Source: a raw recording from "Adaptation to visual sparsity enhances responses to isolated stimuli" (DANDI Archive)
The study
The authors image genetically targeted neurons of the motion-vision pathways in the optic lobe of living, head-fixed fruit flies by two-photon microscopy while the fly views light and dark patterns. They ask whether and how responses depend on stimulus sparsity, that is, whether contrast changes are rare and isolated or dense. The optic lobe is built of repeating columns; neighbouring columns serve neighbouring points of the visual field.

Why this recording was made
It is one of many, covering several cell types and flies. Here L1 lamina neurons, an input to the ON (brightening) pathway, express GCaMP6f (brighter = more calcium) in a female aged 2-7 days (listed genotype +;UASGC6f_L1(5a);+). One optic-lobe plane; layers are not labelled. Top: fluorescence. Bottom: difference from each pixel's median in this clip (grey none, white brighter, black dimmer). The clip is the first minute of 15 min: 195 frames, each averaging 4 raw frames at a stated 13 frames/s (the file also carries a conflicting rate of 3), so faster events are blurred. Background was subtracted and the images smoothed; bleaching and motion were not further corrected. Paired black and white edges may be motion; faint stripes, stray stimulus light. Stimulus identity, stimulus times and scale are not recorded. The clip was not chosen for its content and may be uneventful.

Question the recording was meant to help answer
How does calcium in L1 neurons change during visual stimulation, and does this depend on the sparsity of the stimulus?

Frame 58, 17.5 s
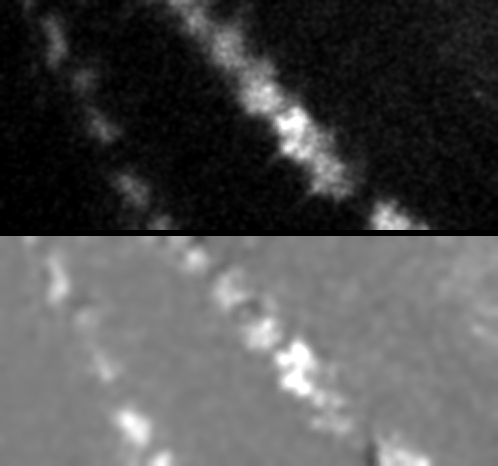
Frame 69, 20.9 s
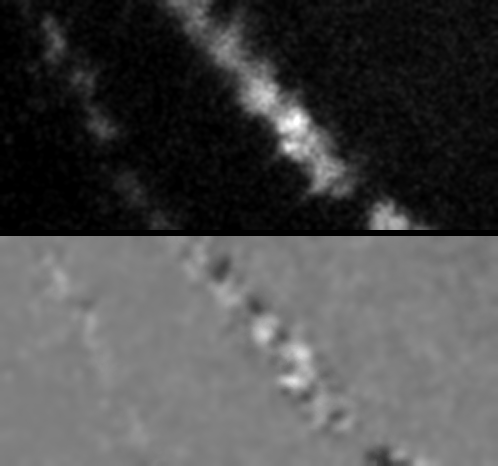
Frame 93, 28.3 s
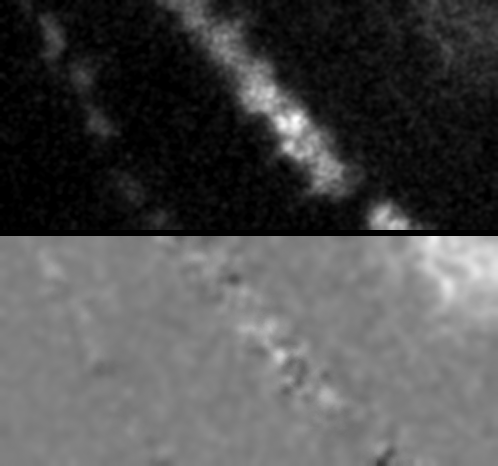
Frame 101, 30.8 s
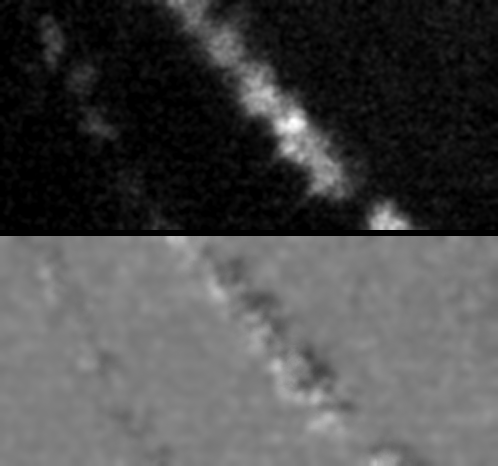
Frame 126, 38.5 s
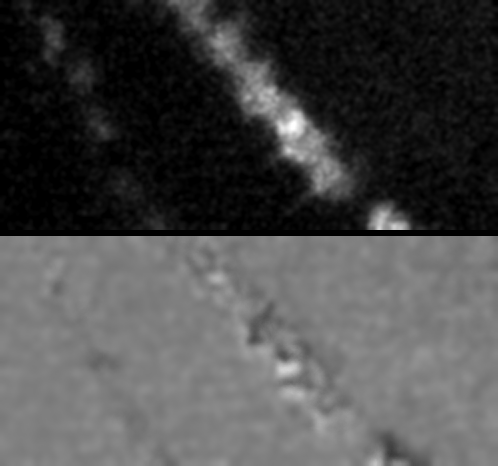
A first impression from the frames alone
The L1 dark response outlasts its earlier counterpart when it follows a steady, sparsely stimulated background. Seen: the two dark steps evoke nearly equal peaks in the faint row (about 80% and 79% above median). The first, after 13 s of flicker, decays with a time constant near 1.6 s to 12% by 20.9 s. The second, after more than 30 s of intermediate light with only rare sweeps, is still about 64% up 1.5 s after onset; the earlier time constant would predict roughly 30%. Inference: L1's transient component may depend on stimulus history, becoming more sustained after sparse stimulation even though the step probably starts from a lower luminance. This bears directly on the sparsity question and the notes did not compare the two decays. Drift and differing step sizes are confounds, and the clip ends before the second decay finishes.

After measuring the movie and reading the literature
Longer dark response in one fly, not established
In one fly, a type of early visual nerve cell seemed to stay active longer when the screen went dark after steady grey than after black-white flicker, but the gap rests mainly on the last frame of the clip and a second fly on the same schedule did not clearly show it.

The decisive tests could not be run: following the second decay past 59.7 s, and averaging many dark steps of each kind. The one replication available, in a second fly, does not clearly support the claim. 

L1 neurons gain calcium when the screen darkens. The first reader noticed that a dark response near 58 s seemed to outlast one near 17 s. Noise in the empty part of the field reports stray screen light, so the stimulus can be partly reconstructed: flicker to 17 s, black to about 21 s, grey to about 58 s, black again. Grey lies midway between black and white, so mean light before the two steps is about equal, although the last second before the first step is white. 

In this fly the faint row peaks equally (0.82 and 0.81) and declines alike for 0.9 s. At +1.2 s it stands at 0.52 after flicker and 0.61 after grey; at +1.5 s at 0.39 and 0.66, where the clip ends. In noise units only the last frame clearly separates (4.7, against 1.6 one frame earlier). All 5 of 5 swellings are higher late, 4 of 5 through late divergence, and masks and registration do not matter, so the gap is seen; but it is one pair of events. 

In the other fly with both steps, the average points the same way only because of one swelling at the field edge. Without it the two curves coincide within 0.7 noise SDs, though baseline subtraction leaves a weak difference. A third fly shows a well-sustained grey-to-black response but no flicker comparison. 

I first explained the gap by lower gain after flicker. The measurement goes against that: dark responses do not shrink during flicker, and in the main fly early cycles fall faster than later ones. The likeliest account is now ordinary variation on top of a known response shape: nominally identical flicker half-cycles here differ more than twofold in peak, and the row sits at slightly different positions at the two times. A real effect of the preceding light level remains possible. Sparsity as such cannot be separated from steady grey. 

The known part is that L1 combines a contrast-coding peak with a luminance-coding plateau (PMC8967382). Only a history dependence of that plateau would be new, and it is not established here. The dataset's abstract does not mention it; the paper was not available. The cause is untested throughout.

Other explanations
1. Real effect of the immediately preceding light (white flash versus grey), not of sparsity: about 30%. For: starting levels differ although mean light matches; the grey-preceded step in rec_16123910 keeps 0.60-0.65 at +2.2-2.5 s, whereas the main fly's flicker-preceded step is down to about 0.24 of its 0.8 peak-level by then (0.24-0.22 above median would be about 0.3 of peak); different flies, so weak. Against: rec_16123818. 
2. Lower contrast gain after flicker: about 10%. For: peaks equal although white-to-black is twice grey-to-black. Against, measured: dark responses do not shrink during flicker; in the main fly trough-to-peak amplitude goes 0.77, 0.33, 0.52, 0.72, 0.96, 0.95, 0.92, and in rec_16123818 there is no steady fall. The first flicker cycle, with least flicker history, has one of the larger falls (0.57 to 0.27), later ones smaller (0.83 to 0.71), opposite to flicker progressively shortening the response. My first draft preferred this; I withdraw it. 
3. Sparsity-specific adaptation: about 7%. The grey period has brief local responses near 27, 40, 47 and 56.5 s, but is also simply steady grey. 
4. Different screen change: about 3%. The proxy drops within about one to two frames and stays near black both times. Residual from the event at 56.3-57.2 s: row 0.10 at 57.5 s.

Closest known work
Nearest opened: PMC8967382. L1 calcium with GCaMP6f has a peak that encodes contrast and a sustained part negatively correlated with luminance. Same: cell, indicator, transient plus plateau to OFF steps. Differs: the passages read do not compare the plateau after flicker and after steady grey. What would be left as new is only that comparison, which is not established here. PMC2628724 (opened): voltage recordings from lamina neurons (LMCs) change over seconds with repeated naturalistic patterns; no dark-step decay in the passages read. PMC2628722: abstract only. Mi1 contrast adaptation (Matulis et al. 2020) is cited inside PMC8967382; the paper was not found.

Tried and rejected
Gain reduction during flicker: measured and not seen. Screen re-brightening in the first dark period: not supported. Onset binning: both onset bins are partial and the first four frames coincide. Masks and registration: no effect. Saturation: the faint row reaches at most grey level 157 in the main clip; in rec_16123818 the row area includes pixels at 255, so its edge swelling is doubtful; no identical consecutive frames in either. Bright row: dominated by drift, undecided. Opening dark period of the clip: not used for the verdict, prior stimulus unknown. Averaging, projection, excerpting: 4-frame averaging blurs onsets by up to 0.3 s but equally for both steps; there is no depth projection, so focus changes in the single plane cannot be excluded; the excerpt is the real problem, since it cuts the second decay at +1.5 s. Deviation: the record was read early, in the same batch as the first measurement.

